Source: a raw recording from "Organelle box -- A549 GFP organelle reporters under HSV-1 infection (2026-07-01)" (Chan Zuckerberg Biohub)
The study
Live A549 human lung adenocarcinoma cells, each well carrying one GFP-tagged organelle marker, are left uninfected or infected with mCherry-tagged herpes simplex virus 1 (HSV-1) at MOI 3 and imaged on a spinning-disk confocal.

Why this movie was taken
It is one of 16 infected fields filmed with this marker; 9 uninfected fields (well A2) are the control. It was not chosen for what it shows, and fields of one well may overlap, so they are not independent replicates. Four panels show one field: top left, GFP-tagged H2BC21 (chromatin marker), maximum projection that may not span the cells' whole depth; top right, label-free phase, one plane; bottom left, the virus's mCherry, which fills infected cells, one plane; bottom right, Hoechst (DNA), one plane. There are 7 frames, at 0, 3, 6, 9, 12, 15 and 18 h after virus was added. Cells can move, divide or detach unseen between frames. Scale 0.351 µm per pixel. Fluorescence is reduced in size, at fixed contrast with gamma 0.7; the brightest parts can saturate. Bleaching, drift and focus are not corrected.

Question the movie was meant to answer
Do chromatin distribution, nuclear shape, cell shape and viral mCherry signal change after HSV-1 is added, and if so, when and in which cells?

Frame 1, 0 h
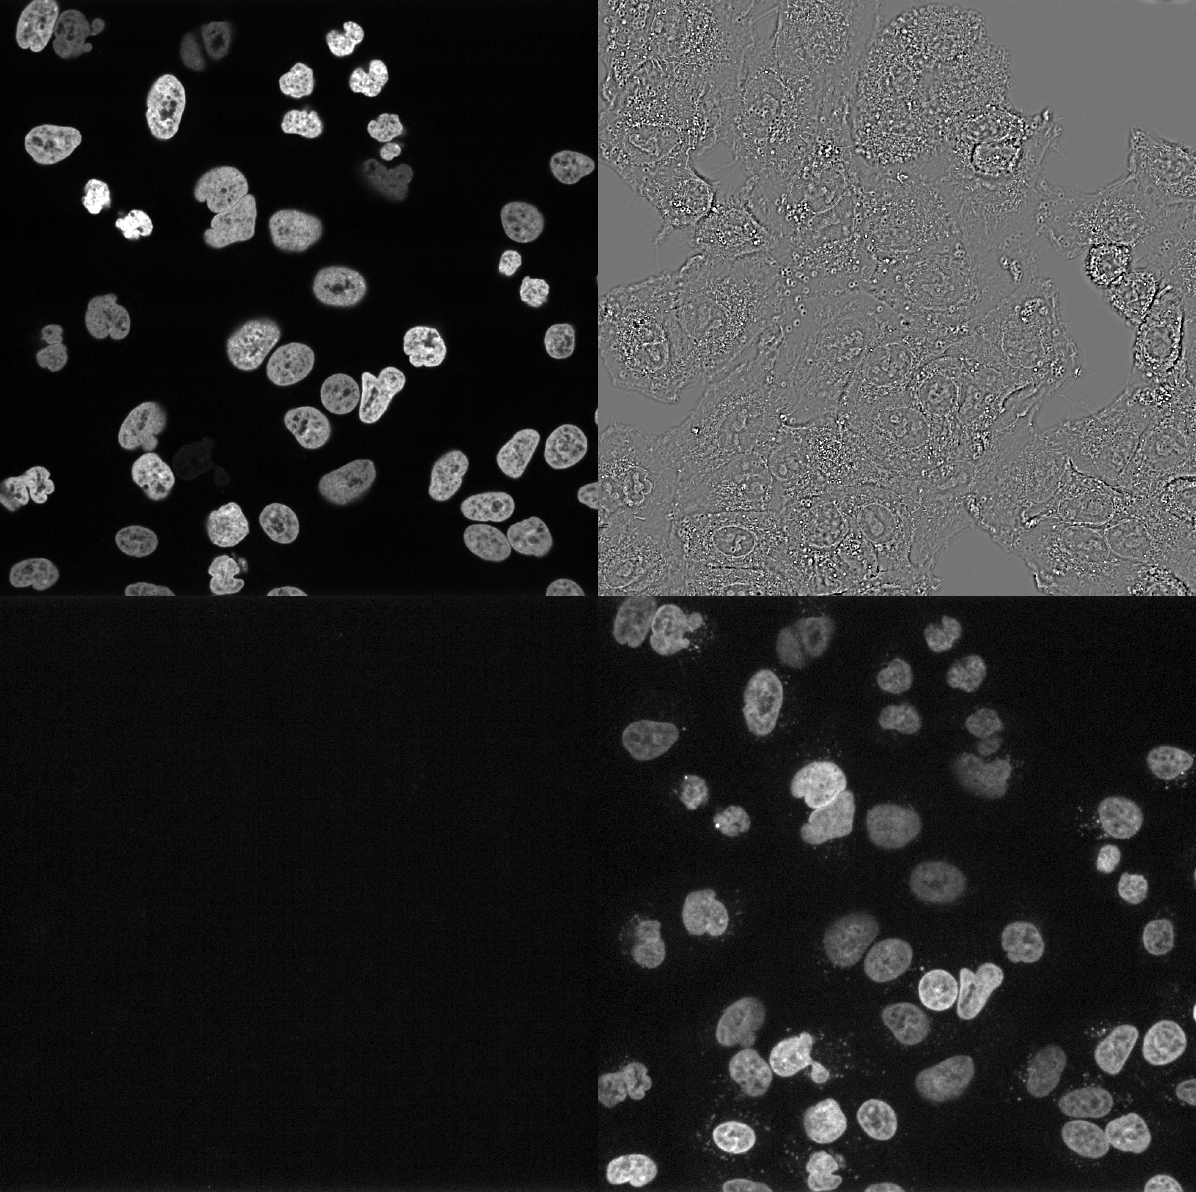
These A549 lung carcinoma cells are still in their pre-expression state: none shows mCherry above background, so viral entry may have begun but no reporter has accumulated. They form a flat, well-spread epithelial sheet with gaps, and only a few cells are more compact and refractile.

In each nucleus, DNA wraps around histones including GFP-tagged H2BC21, so the tag maps chromatin while Hoechst reports DNA independently. Both fill the nuclei with a mottled texture, leaving darker holes that are probably nucleoli. Tag levels vary: one lobed nucleus is bright with Hoechst but nearly lacks H2BC21, which suggests uneven expression rather than lost chromatin. Several pairs of small, bright, crumpled nuclei are probably daughters of recent divisions, still decondensing and expanding. Lobed nuclei and small satellite bodies are already present, so such shapes alone cannot be credited to virus.

In other work, HSV-1 capsids dock at nuclear pores and inject DNA, and growing replication compartments push host chromatin toward the nuclear edge. At MOI 3, roughly 95% of cells should receive at least one infectious unit if the titre holds for A549. The experiment asks whether mCherry, chromatin reorganisation and cell rounding follow, and in which cells.

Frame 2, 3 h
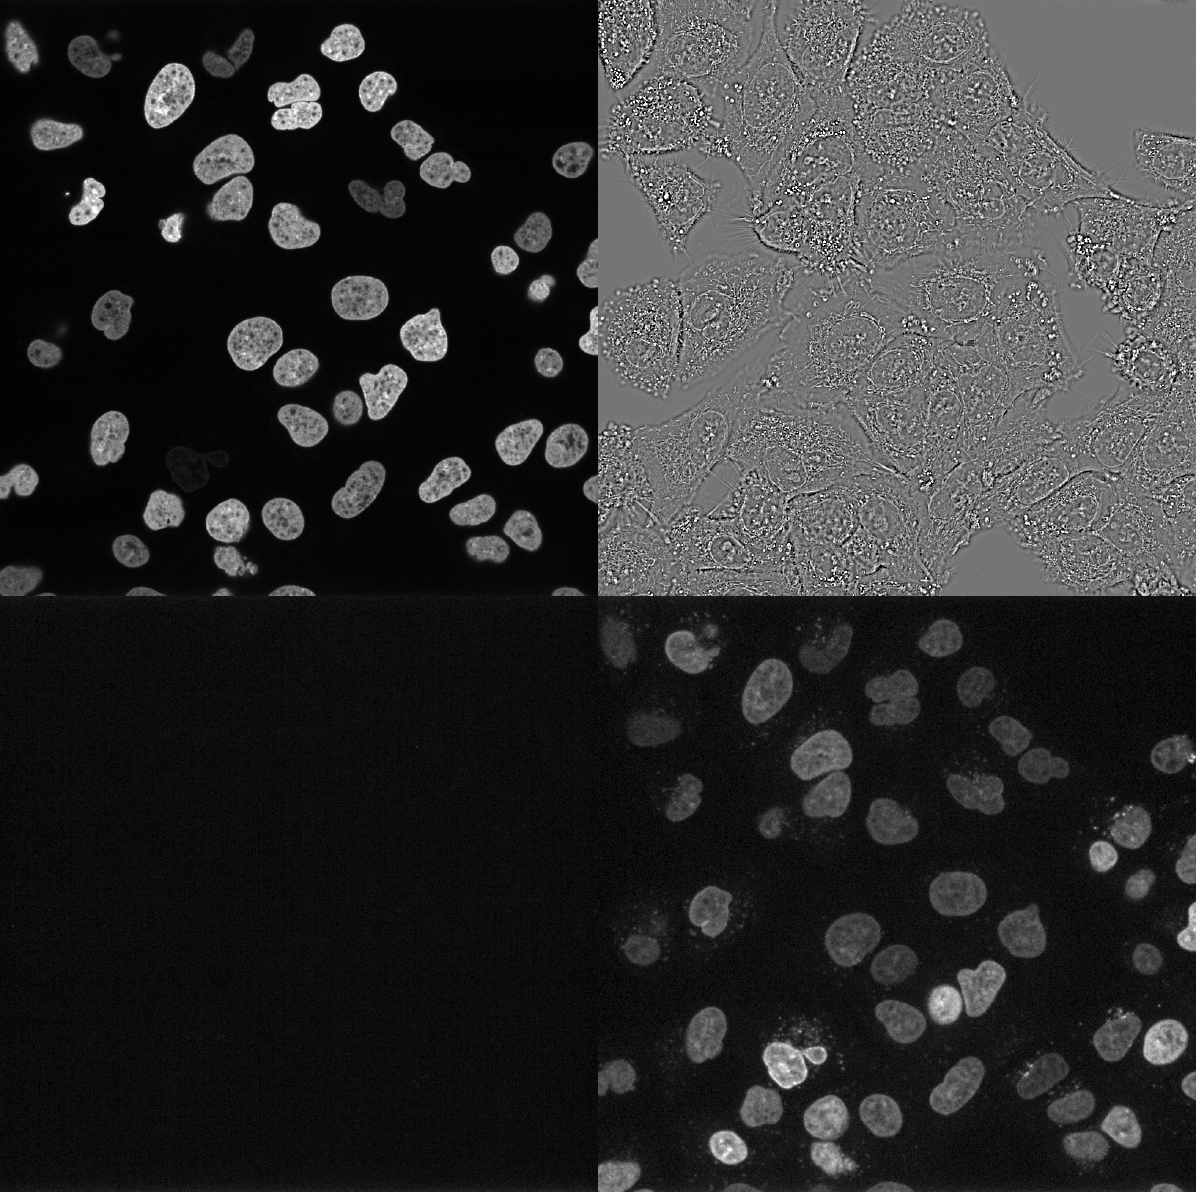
The infection is still silent by reporter: no cell has mCherry above background, although undetected early viral expression remains possible. Chromatin has nonetheless changed in many nuclei. Where H2BC21 outlined a few large, irregular holes, probably nucleoli, it now surrounds many small, round ones; the large oval nucleus mid-field shows this clearly, while a few nuclei keep large holes. The largest hole in a typical nucleus has about halved, from roughly 9 to 5 µm². Two other infected fields shift the same way, one strongly and one slightly, whereas holes in three uninfected fields do not shrink, so this is probably an early effect of the virus or its inoculum, although each condition is one well. Nucleoli may have fragmented, or small chromatin-poor domains may have formed. In other work HSV-1 disperses nucleolar proteins (PMC3019417), and its early replication sites are small nuclear foci, but nothing here marks nucleoli or viral DNA. There is no wholesale margination of chromatin.

Most of the small, crumpled nuclei in the upper field are now smoother, larger and dimmer, supporting post-mitotic decondensation. One left-hand nucleus stays small, bright and crumpled, so it may instead be stressed or dying.

Some cells have pulled in their edges, leaving spiky retraction fibres and wider gaps, while a compact right-hand group has spread. The sheet as a whole still covers as much ground as at 0 h, so retraction is local.

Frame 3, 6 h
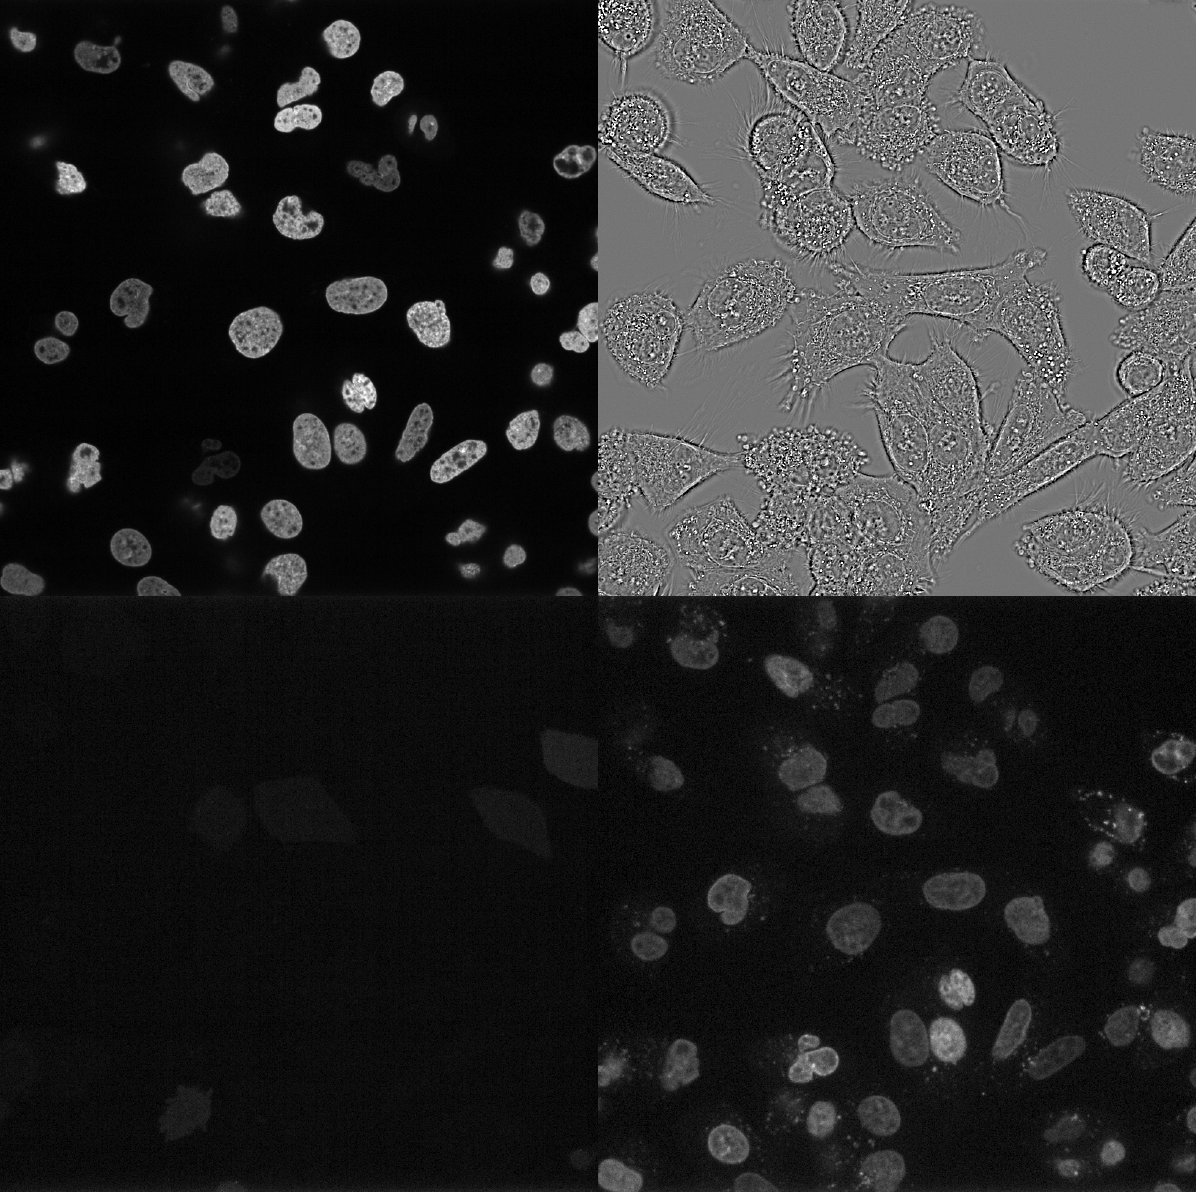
Viral gene expression has become visible: a handful of cells now contain faint mCherry filling the whole cell, while most remain at background. Reporter detection therefore begins between 3 and 6 h, unevenly, and dark cells may still be infected, since mCherry must accumulate and mature.

Chromatin reorganises in some of these cells. One of the brightest positive cells, near the right edge, has H2BC21 and Hoechst pushed into a rim and strands around large voids. The positive spindle-shaped cell below it has a darker, hollowed nucleus, and the central upper one has turned from a mottled bean into a notched nucleus with large holes. Growing viral replication compartments probably displace the chromatin, although no marker shows viral DNA. Holes also persist in mCherry-negative mid-field nuclei, and have enlarged in one elongated nucleus, so holes do not by themselves identify reporter-positive cells.

Cells have retracted across the field, some rounding and leaving radial fibres: the ground they cover falls from about 84% to 75%, and the typical nuclear outline shrinks from about 200 to 165 µm². Uninfected sheets stay flat and keep spreading over the same hours, with nuclear size unchanged, so the retraction goes with the infected well. mCherry-negative cells retract too, so it probably reflects infection, or the inoculum, acting before the reporter can be seen. One coarsely clumped central nucleus may be condensing for mitosis or under stress.

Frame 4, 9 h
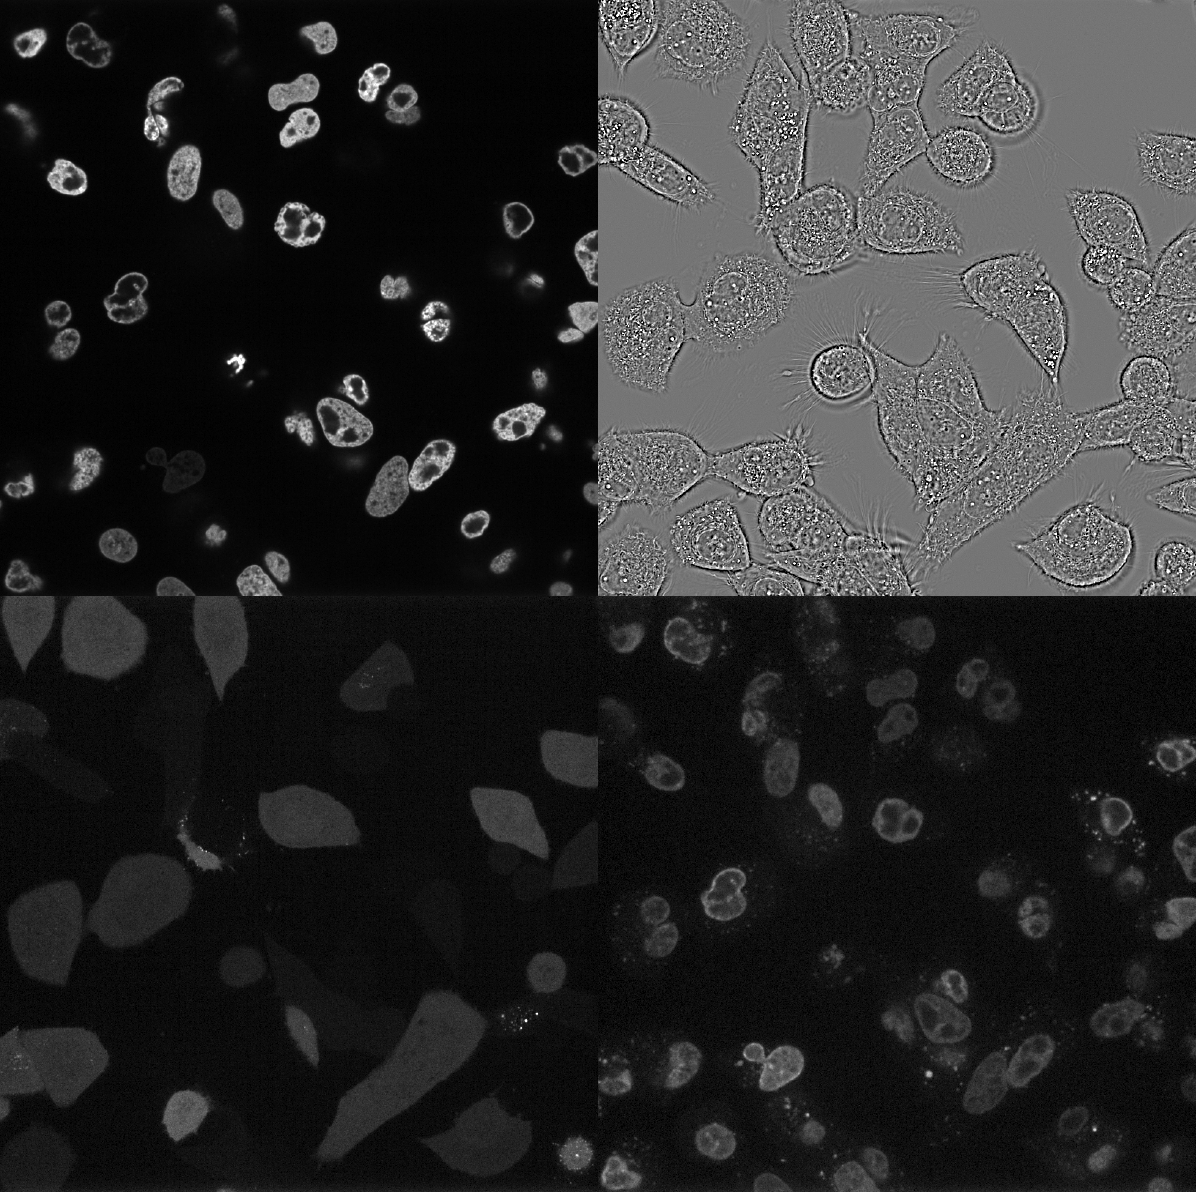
Infection has moved into widespread viral expression: about half the cells now carry clear mCherry, brighter in those already positive at 6 h. The spread in brightness could come from different viral doses or start times. The first bright mCherry puncta have appeared in a few cells.

Many nuclei now open large chromatin-poor voids, only loosely in step with the reporter: voids fill over a fifth of the interior in 9 of 19 positive nuclei and 5 of 17 dim ones. The positive spindle-shaped cell on the right has lost its nuclear mottling, leaving a thin H2BC21 rim around an almost empty interior. The bean-shaped nucleus on the left went from mottled to rimmed as its cell turned positive. Hoechst also outlines these rims, so DNA itself has moved, probably displaced by replication compartments; in other infected cells tagged H2B is displaced as viral ICP4 regions grow between 6 and 11.5 h (PMC6832731). The large mid-field nucleus has big voids in a nearly dark cell, so displacement can precede bright mCherry. In the positive two-nucleus cell at the left, one nucleus has hollowed while the other stays mottled, despite one shared cytoplasm.

Cell rounding is not tied to expression, as several bright cells remain flat. One weakly positive central cell has rounded on retraction fibres around tightly condensed H2BC21, with small fragments lying apart from the main mass. It is either in mitosis with stray chromosomes or dying. Gaps have widened, and several mid-field nuclei can no longer be traced.

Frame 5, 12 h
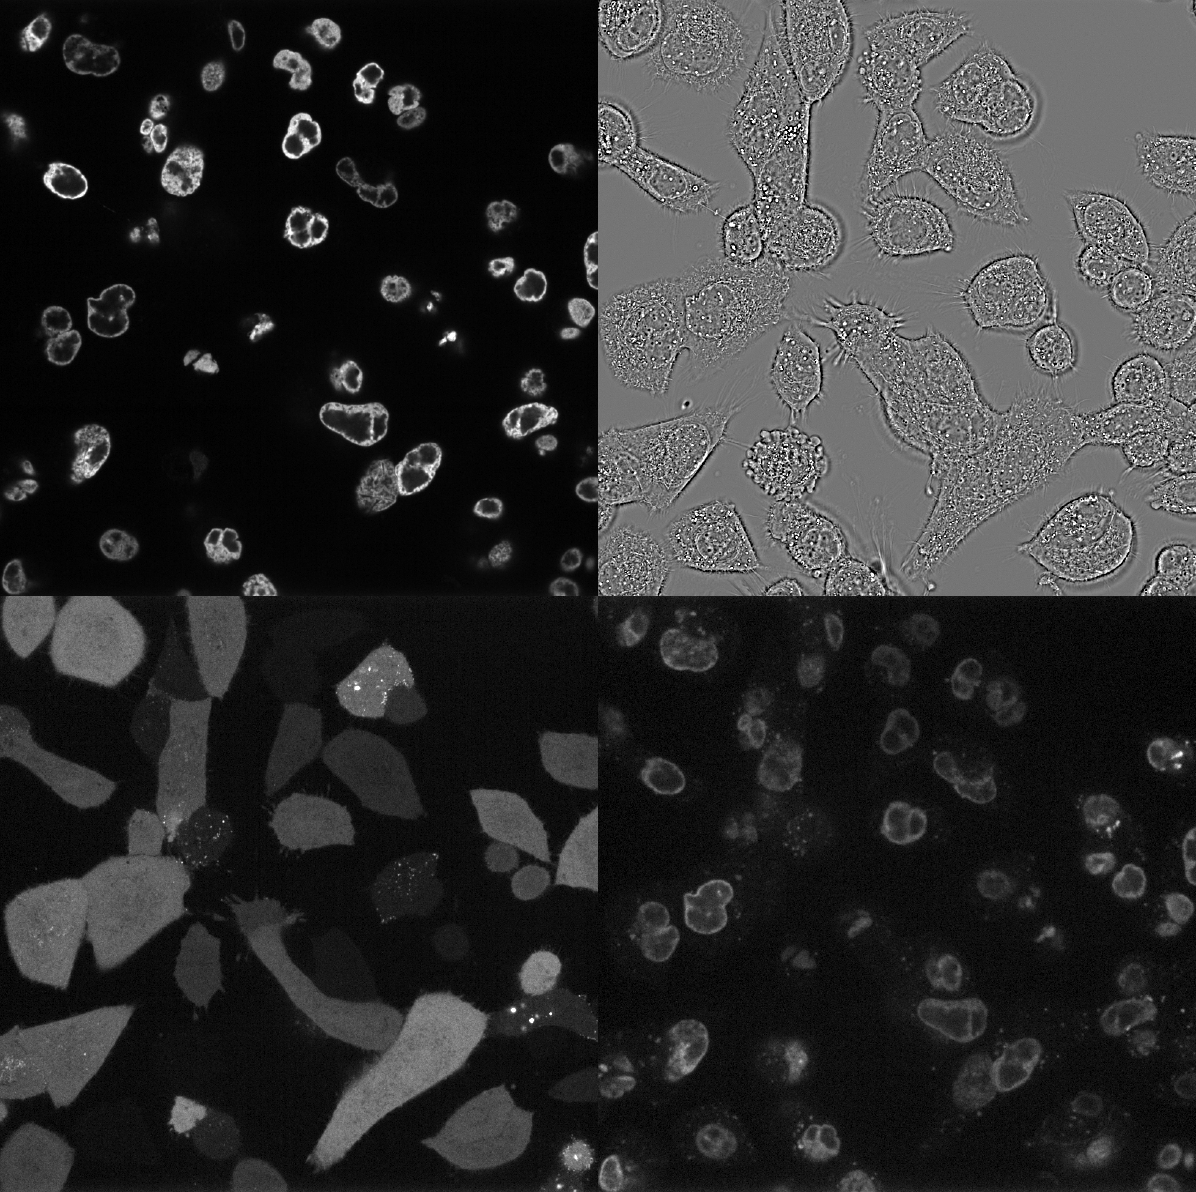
Most cells are now expressing viral genes: mCherry fills cells that were dark at 9 h and has brightened in earlier positives, as expected from staggered starts and continued synthesis.

Chromatin margination spreads with it, and about two thirds of nuclei now contain large voids, which at most a few do in uninfected fields. The large mid-field nucleus and one of the touching pair to its right have lost mottling for a rim and septa of H2BC21 around large voids; the upper central and left-edge nuclei have done likewise. Hoechst agrees, consistent with expanding replication compartments. In the left two-nucleus cell the lagging nucleus has now hollowed too, so the two were out of step rather than different in outcome. The other nucleus of the touching pair has no rim, only coarser, streaky chromatin, and it looks blurred in the Hoechst plane, so it may lie at another height.

In place of the rounded central cell, two spiky, weakly positive cells each hold compact chromatin. This favours mitosis over death, though the division itself was not seen. The lobed, H2BC21-poor cell has rounded and blebbed, and its large nucleus has collapsed into a small compact body in both H2BC21 and Hoechst. It is probably dying, yet lacks clear mCherry, so infection is not established as the cause. Many bright cells remain spread. mCherry puncta have multiplied in several cells and may be vesicular.

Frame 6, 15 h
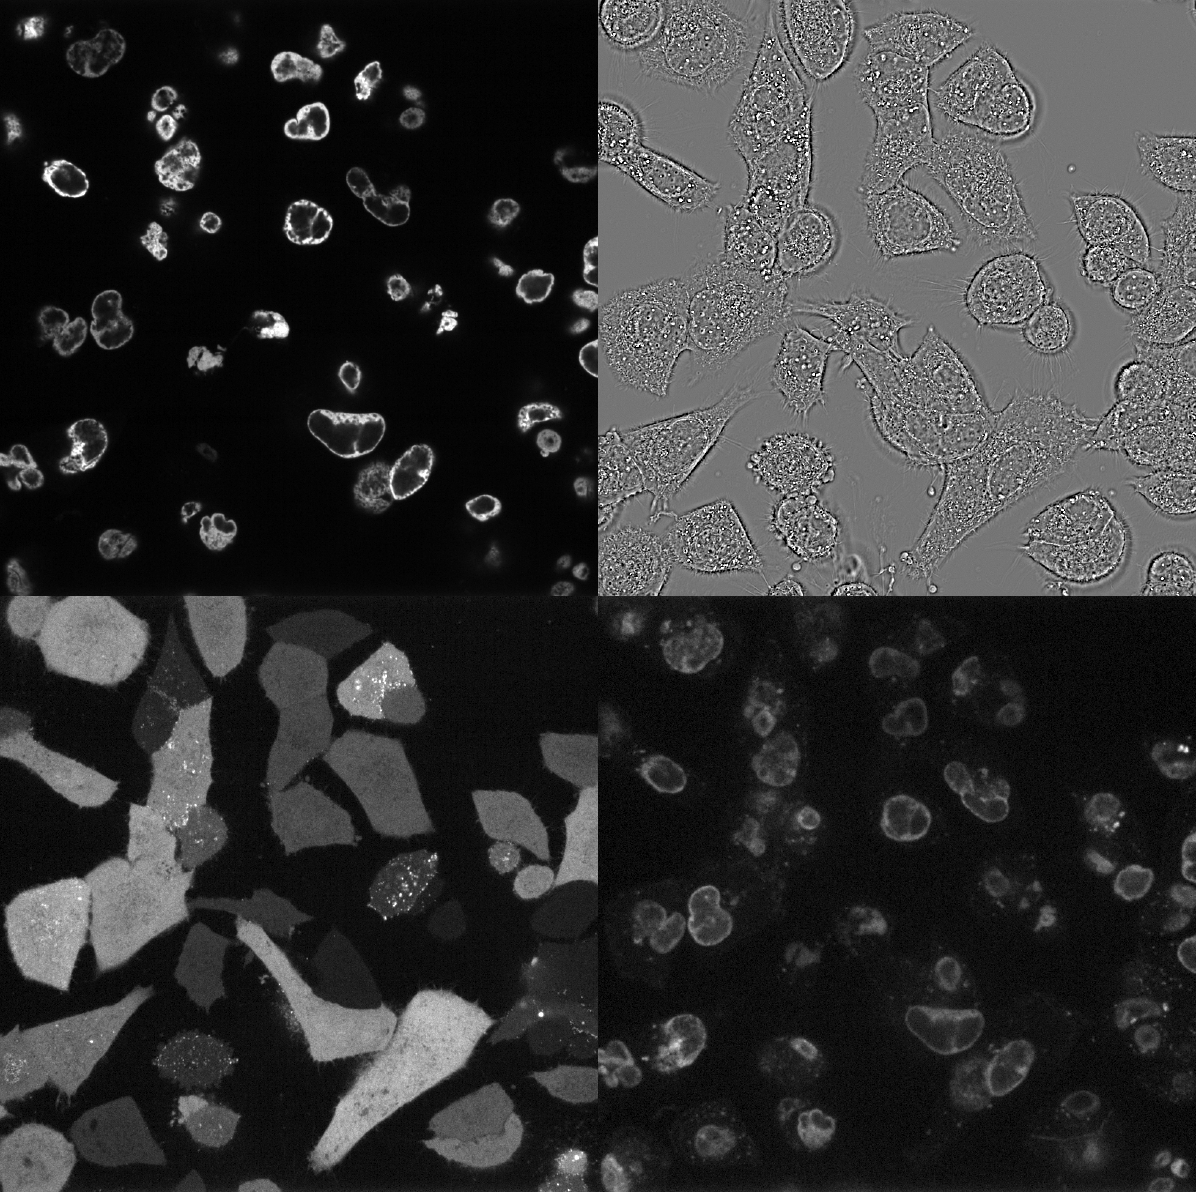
Infected cells are deep into viral expression: mCherry has brightened in most positives, and the upper central cells, faint or nearly dark at 12 h, are now clearly positive. A few stay faint.

Chromatin-poor spaces persist and some enlarge. The large mid-field nucleus is still crossed by an H2BC21 septum, with more H2BC21 heaped along its upper edge, so its voids have not fully merged. The upper central nucleus keeps a strong rim around a wide void. Hoechst matches both, consistent with large replication compartments. The unrimmed member of the touching pair still resists. It appears to lie in the same bright cell as its rimmed neighbour, but at 6 h the elongated nuclei here were in separate cells, so overlap, or fusion, could explain the pairing.

The two putative daughters have spread and lost most spikes, but their chromatin remains clumped. A faint H2BC21 strand now runs between them, which strongly suggests that they are sisters joined by a chromatin bridge. Their mCherry has not risen since 12 h.

The blebbed, lobed cell now has weak, punctate mCherry, so the earlier absence of reporter no longer argues against infection; its nucleus stays collapsed. Its positive neighbour has also compacted. mCherry puncta have multiplied, probably in vesicles, yet most bright cells remain spread.

